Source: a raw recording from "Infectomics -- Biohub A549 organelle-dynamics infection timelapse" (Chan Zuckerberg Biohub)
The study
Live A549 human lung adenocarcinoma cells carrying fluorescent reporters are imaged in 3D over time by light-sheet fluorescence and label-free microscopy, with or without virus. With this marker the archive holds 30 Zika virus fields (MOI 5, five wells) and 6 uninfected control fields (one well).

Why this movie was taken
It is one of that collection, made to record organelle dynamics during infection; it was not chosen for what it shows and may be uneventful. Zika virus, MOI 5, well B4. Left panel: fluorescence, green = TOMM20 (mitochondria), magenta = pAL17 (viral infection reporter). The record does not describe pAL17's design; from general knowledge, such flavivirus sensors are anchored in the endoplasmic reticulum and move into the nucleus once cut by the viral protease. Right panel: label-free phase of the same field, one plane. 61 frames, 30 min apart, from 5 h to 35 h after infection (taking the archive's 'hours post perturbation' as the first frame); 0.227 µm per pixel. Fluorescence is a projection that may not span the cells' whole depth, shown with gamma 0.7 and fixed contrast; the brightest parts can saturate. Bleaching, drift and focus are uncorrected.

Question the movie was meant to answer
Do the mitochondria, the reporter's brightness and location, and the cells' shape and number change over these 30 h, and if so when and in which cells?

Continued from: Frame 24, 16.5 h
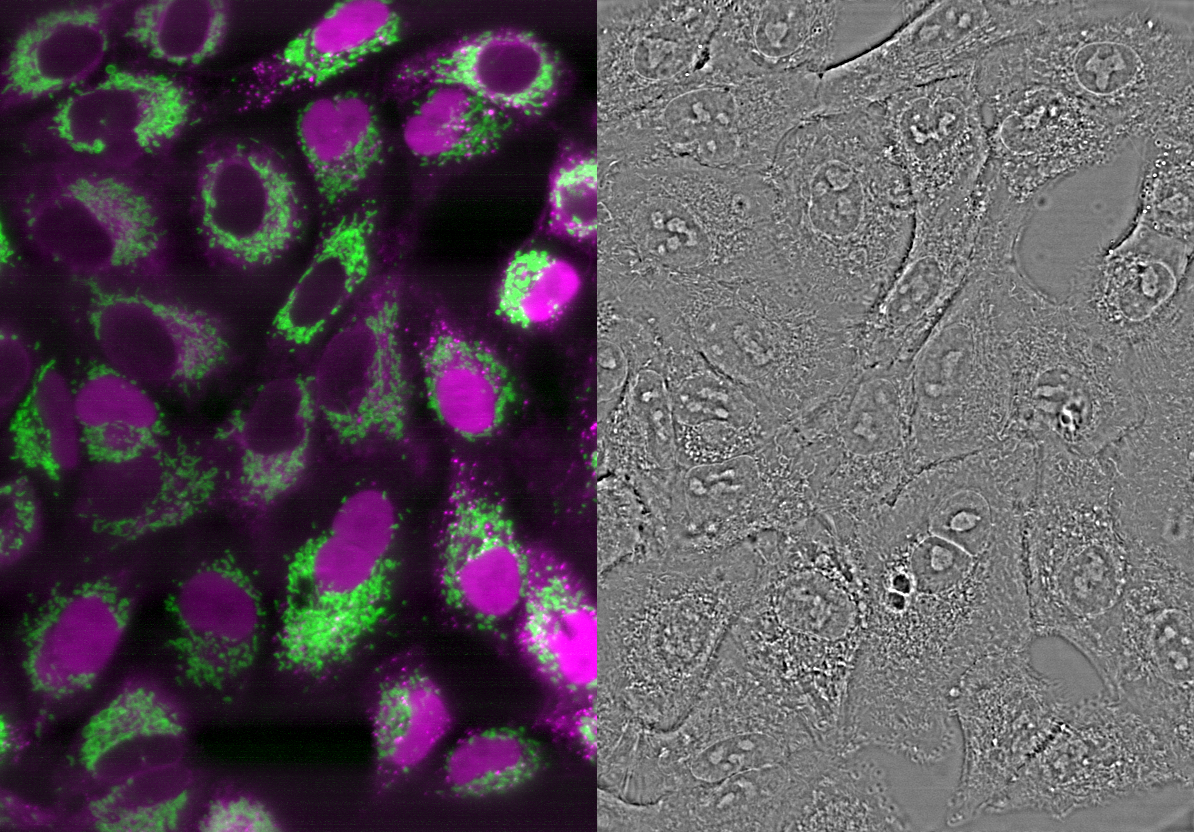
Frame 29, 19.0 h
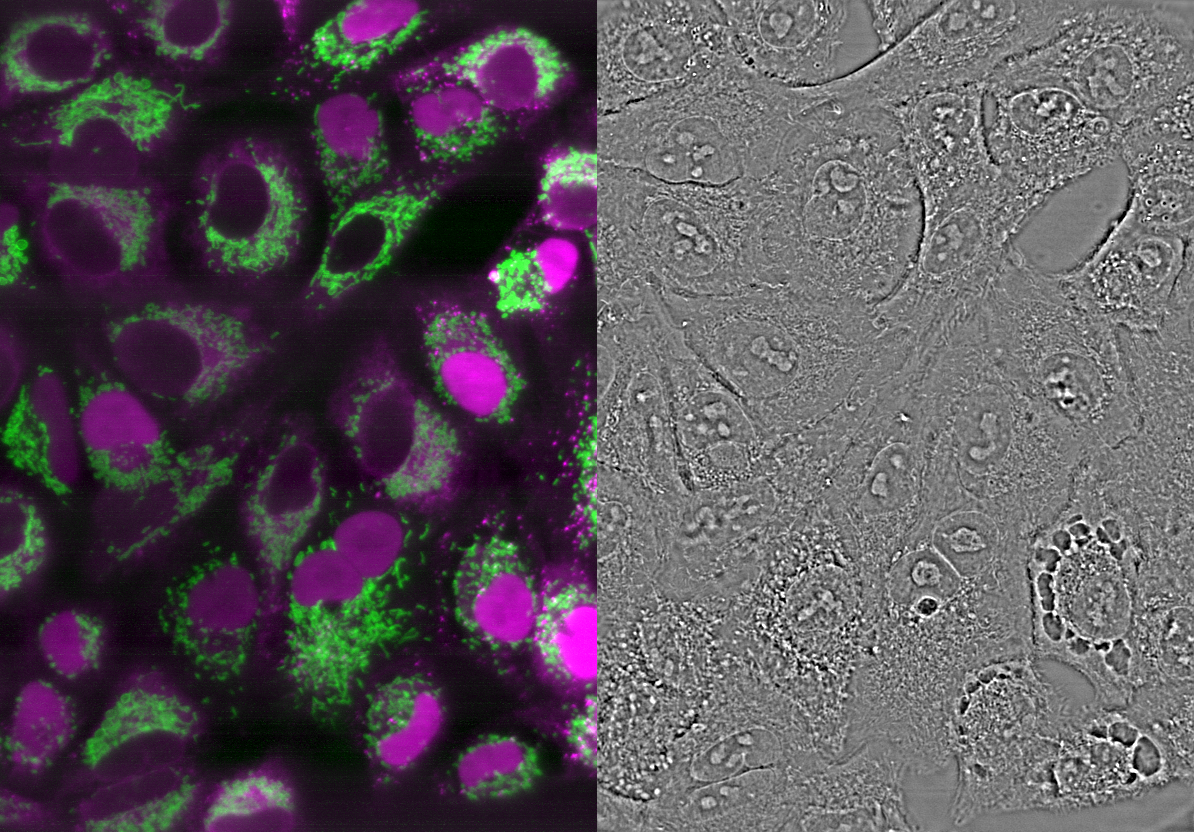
The first conspicuous cytopathic change now appears: several cells are building large vacuoles. In the puncta-rich neighbour whose nuclear pAL17 had been rising, small vacuoles appear at the cytoplasmic rim by 17.5 h, then enlarge into a ring by 19.0 h. Similar vacuoles form in the lower right of the two cells below the gap, probably the earlier daughters, by 18.0 h, and its partner shows them by 19.0 h. All three have nuclei well above their cytoplasm in pAL17. Elsewhere Zika drives ER-derived vacuoles that end in a paraptosis-like death (PMC6971992), a plausible cause here, but swollen endosomes or macropinosomes remain possible. The brighter candidate above lacks this ring, so nuclear signal alone does not predict it.

Mitochondria persist inside the ring as short pieces. In the compact cell, TOMM20 marks coarse, rounded bodies clustered away from a very bright nucleus, making genuine fragmentation or swelling more likely.

Division also continues, and reporter activation does not prevent it: a lower sheet cell whose nucleus was already about 1.7 times brighter than its cytoplasm rounds at 17.0 h, splits by 18.5 h, and its daughters flatten by 19.0 h with nuclear pAL17 restored.

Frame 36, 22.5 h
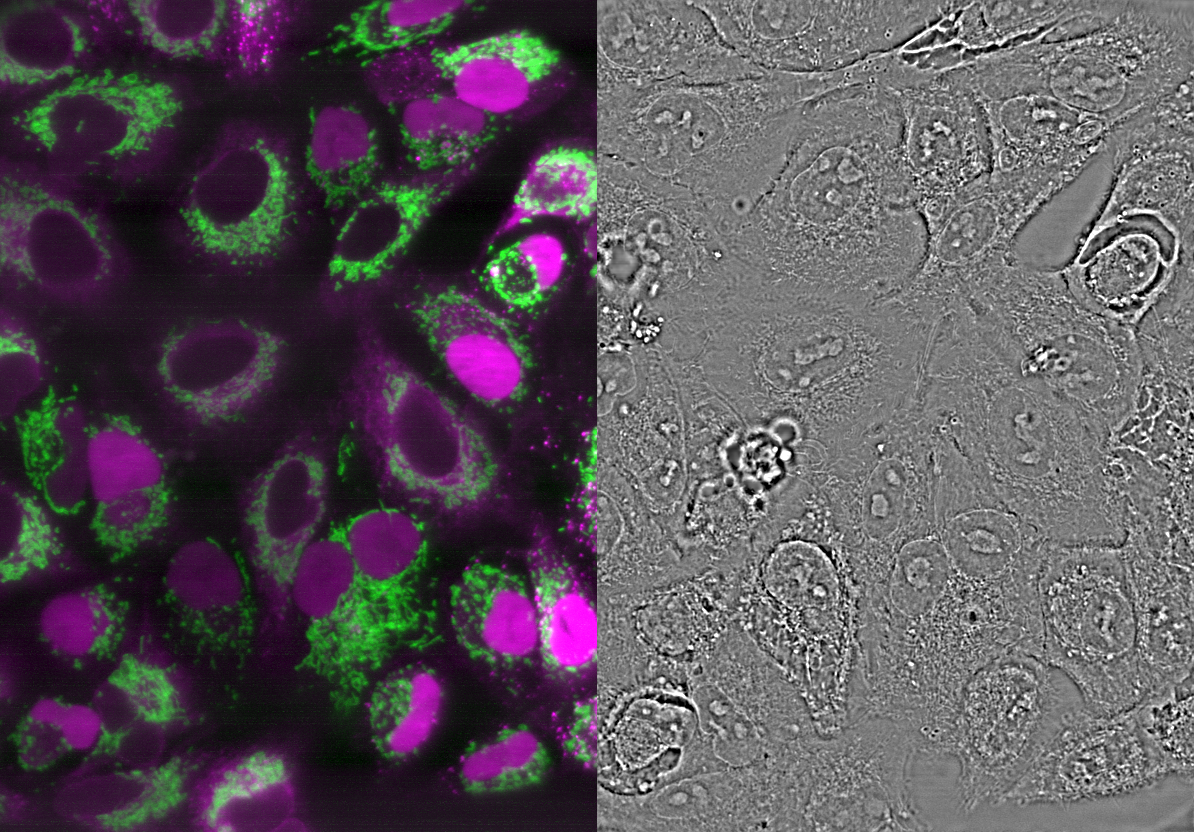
Infection-related stress and cell death are now diverging between cells. A flat cell with threadlike mitochondria and weak nuclear pAL17, left of centre, breaks into refractile blebs by 19.5 h as its TOMM20 network vanishes; apoptosis is likely, and the blebs persist. Its nucleus was never clearly brighter than its cytoplasm, so Zika is not established as the cause of this death.

The vacuoles prove reversible: the two lower cells lose most of theirs by 21.0 h and the puncta-rich cell by about 22.0 h, just as a reporter-bright daughter at lower left develops its own from 21.5 h. Swollen endosomes or macropinosomes now look likelier than terminal paraptosis. The compact cell does worse, rounding within a crescent-shaped space while TOMM20 forms a ring around a hollow centre beside its bright nucleus. A giant vacuole or partial engulfment by its neighbour could explain this.

Protease activity gains another candidate: the upper right-hand cell's nuclear pAL17 more than doubles from 19.0 to 22.5 h and overtakes its cytoplasm. Its left neighbour, the first candidate of all, slowly dims instead, yet its nucleus stays about twice as bright as its cytoplasm, so bleaching or falling reporter synthesis explains this better than lost activity. The binucleate cell's nuclei separate, yet its mitochondrial network stays intact.

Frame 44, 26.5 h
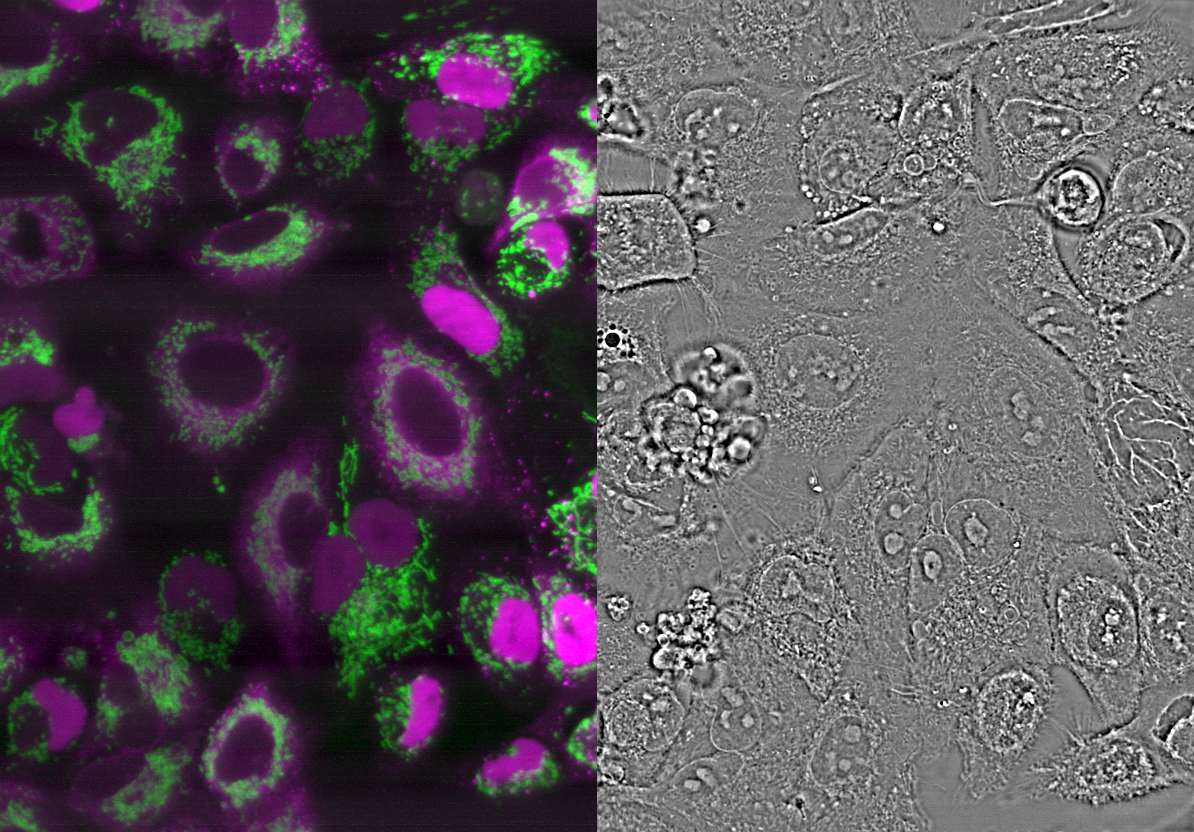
Death and division are now running side by side, and two of the three dying cells carried strong nuclear pAL17. The first to die is a weak-reporter cell in the upper centre: it blebs by 24.5 h, loses its TOMM20 network by 25.0 h and leaves a rounded remnant. A reporter-bright cell at lower left then fragments by 26.0 h. Another, left of centre, does so between 26.0 and 26.5 h, its nuclear signal shrinking into lobes. This abrupt blebbing suggests apoptosis. Zika could have triggered it in the bright cells, but the weak-reporter death shows that a high nuclear signal is not required.

Nor is high signal sufficient: the bright cell above and right of the binucleate cell keeps its TOMM20 network.

Meanwhile a weak-reporter cell loses its clear nuclear outline at 25.0 h and becomes two cells by 26.0 h, sharing its mitochondria. At the left edge, another contracts onto retraction fibres at 26.5 h, with pAL17 around a dark centre, probably entering mitosis.

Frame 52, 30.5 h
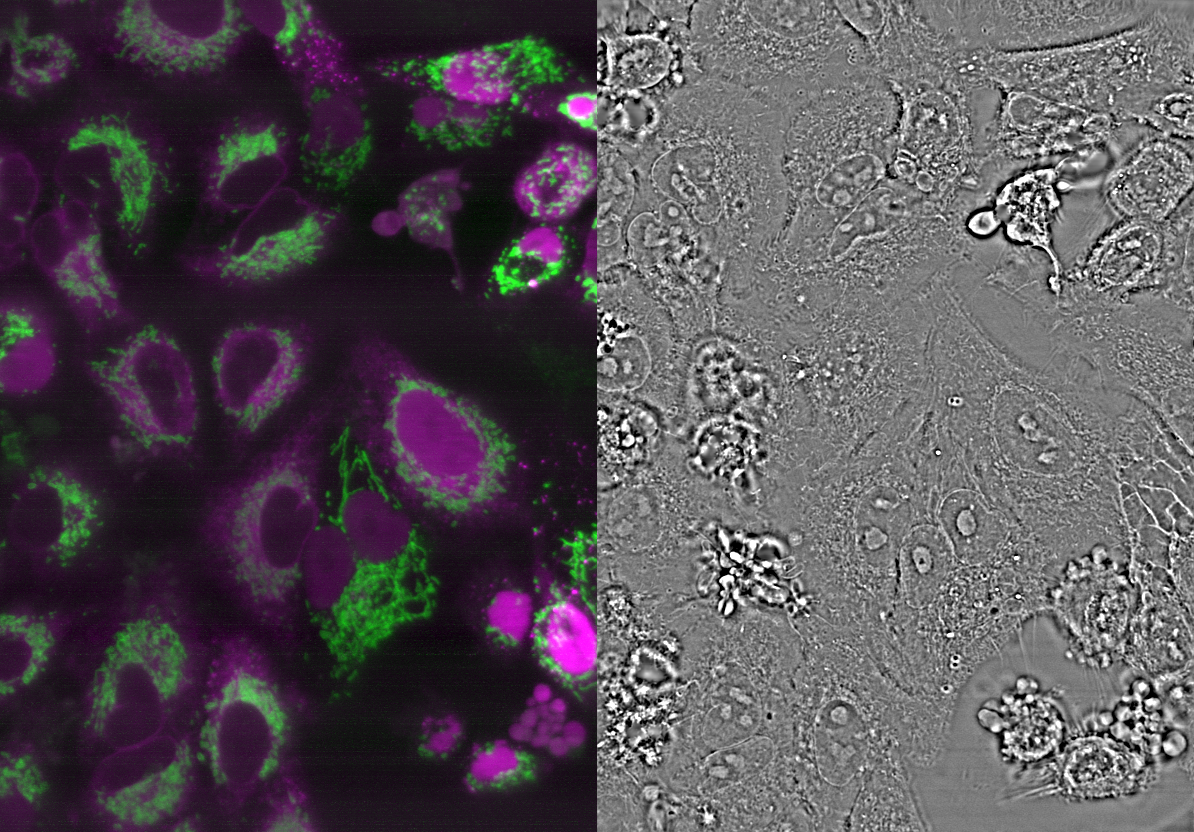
Cell death now spreads through the cells that activated the reporter, while cells with dark nuclei keep dividing. The bright cell above and right of the binucleate cell keeps its TOMM20 network until 29.0 h but is a shrunken, blebbing body by 29.5 h, so it was probably delayed rather than spared. A bright cell at lower left, one of the daughters born near 18 h, blebs by 29.0 h, and cells around the lower-right gap collapse at 30.0–30.5 h, losing or clumping their mitochondria; most of these were reporter-bright. Two dimmer cells also die, one left of the binucleate cell by 27.0 h and a narrow one at the left edge by about 27.5–28.0 h. Both are faint overall, but their nuclei had been brighter than their cytoplasm since about 12–14 h, so they too had probably cleaved the reporter. This association strengthens the case for Zika-driven apoptosis.

The large flat cell beside the binucleate cell becomes a new protease candidate: its nuclear pAL17 climbs from about 28.0 h while its cytoplasm dims and its mitochondria stay intact.

The left-edge cell that had rounded becomes two by 27.0–27.5 h. Left of the large flat cell, another with a dark nucleus divides between 29.0 and 30.0 h; by 30.5 h both daughters have reformed nuclei and share the mitochondria.

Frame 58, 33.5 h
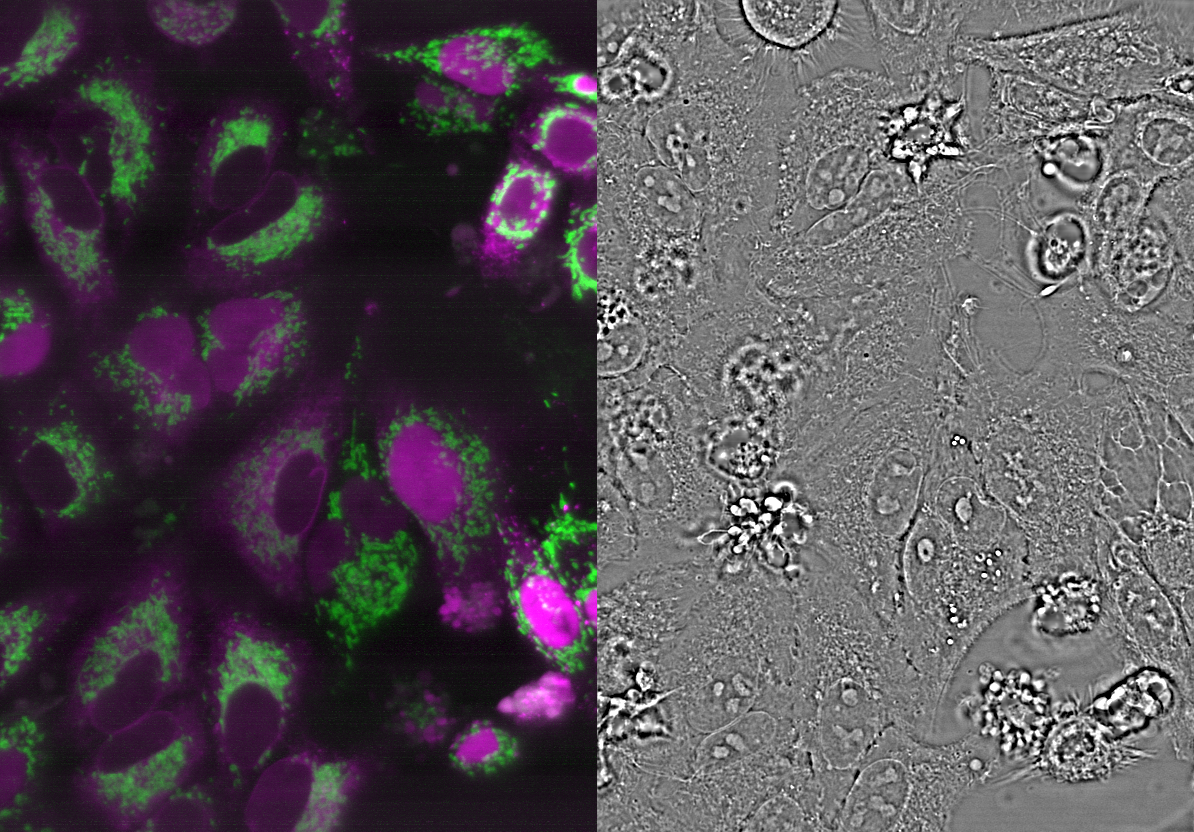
Death becomes more destructive at the right of the field while division continues beside it. The compact cell with clumped mitochondria loses its bright nucleus by 31.0 h and most of its TOMM20 by 31.5 h, leaving a faint ghost that fades; membrane rupture probably let the contents escape. The reporter-bright body beside the lower-right gap abruptly dims into lobes by 31.5 h, fitting late apoptotic breakup. In the upper centre, the left cell of the original pair blebs by 31.0 h and shrinks to a spiky remnant. It is dim by now, but its nucleus had outshone its cytoplasm since about 12–13 h, so reporter activation preceded this death too.

Right next to the compact cell, its upper neighbour, whose nucleus was darker than its cytoplasm, rounds at 30.5 h, is two cells by 31.0 h and shares its mitochondria as tight rings around both new nuclei.

The large flat cell survives: its nuclear pAL17 stays high while its mitochondria open from a close ring into scattered short pieces, perhaps early fragmentation or simply redistribution. The binucleate cell's upper mitochondria thin into a tail.

The daughters born near 30 h gain nuclear pAL17 and shift mitochondria aside. Post-mitotic import could contribute, but the pair born near 26 h in the upper centre still has dark nuclei, so new protease activity is also plausible. At the top edge, another cell rounds onto retraction fibres by 33.5 h, probably entering mitosis.

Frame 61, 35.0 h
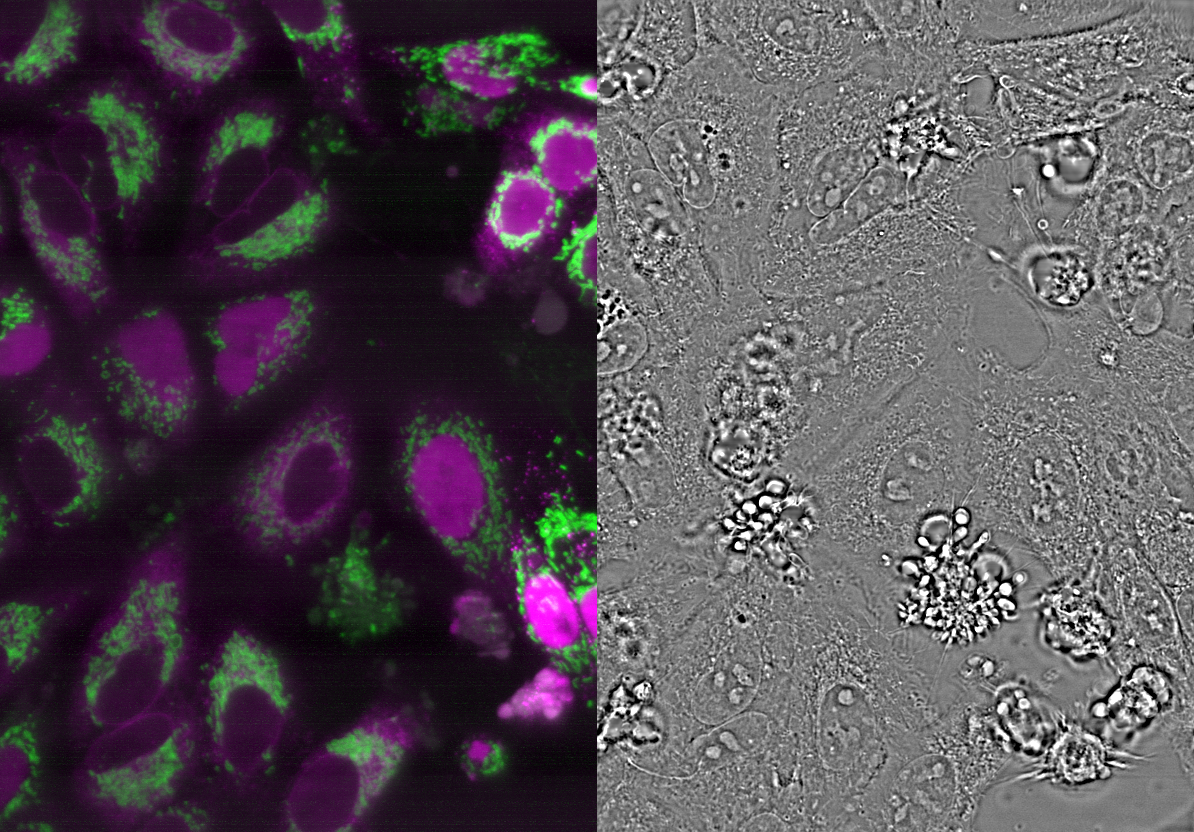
Death now takes the binucleate cell, some 22 h after pAL17 moved from its cytoplasm into its nuclei. Its mitochondrial network stayed intact until 33.5 h. By 34.0 h it has detached into a blebbing mass with clumped mitochondria, and by 34.5–35.0 h TOMM20 is mostly diffuse haze within the blebs, with a few fragments left. Apoptosis is likely, and Zika is a plausible cause: the nuclei were dim by the end, but they remained about twice as bright as the cytoplasm. The large flat cell beside it, which activated the reporter only from about 28 h, keeps its bright nucleus and scattered mitochondria, so time since activation may matter more than brightness. The first cell to activate is also still attached, so the delay varies. Beside the lower-right gap, a reporter-bright body shrinks to a small remnant with little TOMM20.

The top-edge cell re-spreads by 34.0 h around one dim nucleus, with no second daughter visible, so my mitosis reading is unconfirmed. The pair born near 30 h still have elevated nuclear pAL17, at or above their cytoplasm, which favours protease cleavage over import alone; the right-hand pair born at 31 h also fill their nuclei.

Over 30 h, reporter activation was patchy and preceded most deaths by many hours, and mitochondria often stayed networked until shortly before collapse.

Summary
Zika depends on remodelled ER for replication, and its protease should free ER-anchored pAL17 to enter the nucleus; TOMM20 shows whether the mitochondria withstand this. From 5 to 9 h the A549 cells crawled, adhered and redistributed largely intact mitochondria, with reporter balance like that of uninfected wells. One nucleus began to brighten by about 9 h and overtook its cytoplasm by 11 h. The pair's other cell and the binucleate cell followed at 11–13 h, and by 17 h about a third of nuclei clearly outshone their cytoplasm. The large flat cell switched late, from about 28 h. Vacuoles appeared from 17.5 h, in one cell not until 21.5 h, and mostly cleared within hours. Divisions ran throughout, including near 14, 18, 26, 27, 30 and 31 h. Blebbing or collapsing deaths, mostly probably apoptotic, began by 19.5 h, increased after 24.5 h and peaked at 29–31 h; the binucleate cell died at 34 h, some 22 h after it switched. Mitochondria often stayed networked until shortly before collapse.

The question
The movie answers most of it. The reporter moves cell by cell. Nuclei clearly brighter than cytoplasm are almost absent at 5–9 h, about 17% at 13 h and 33% at 17 h, then fall to roughly 20% by 33–35 h as switched cells die. In two uninfected fields they stay at 0–2% while nuclear signal drops about two- to threefold, so absolute brightness understates activation in dim cells. Mitochondria mainly relocate in surviving cells; the compact cell's clumped, ring-shaped network (19–31 h) and the collapse in dying cells are the clear exceptions. Shape changes from spreading to blebbing, most plainly from 26.5 h. Of about 14 deaths, at least 11 followed reporter relocation, by about 14–22 h where it could be timed. Uninfected fields became confluent with only occasional refractile bodies, whereas here deaths offset divisions. Zika is the likely cause of most deaths, but without viral staining this is unproven.

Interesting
1. Two cells died at 19.5 and 24.5 h without clear nuclear reporter, while the first cell to switch was still attached at 35 h. Low reporter expression, death before enough cleavage, signals from infected neighbours or background death could explain the first; a slow or restrained infection the second. Interferon is not an obvious killer, since RIG-I signalling protects A549 cells from Zika-induced apoptosis (PMC7349056). Compare death rates with uninfected fields, stain for NS3 or dsRNA, and block interferon signalling or caspases.

2. Vacuoles filled the cytoplasm of four reporter-positive cells and largely cleared within hours, yet three of them died about 5–9 h later and the fourth shrivelled. This could be transient macropinosome or endosome swelling, or ER stress that recovers only for a time. I am confident of the reversal and the later deaths, not of the compartment. Add dextran with ER and endosome markers, and inhibit PIKfyve or macropinocytosis.

3. Reporter state diverges between lineages. The parent of the 30 h pair had a dark nucleus at 26.5 h, yet both daughters are bright at 35 h, and the 31 h pair also fills its nuclei; the 26 h pair stays dark for nine hours. Two mothers with bright or filling nuclei divided near 14 and 18 h, and their daughters stayed bright until at least three of the four died. Inherited infection is plausible, and the dark pair argues against mitotic import alone; confidence is moderate. Track lineages with an uncleavable reporter and uninfected divisions.

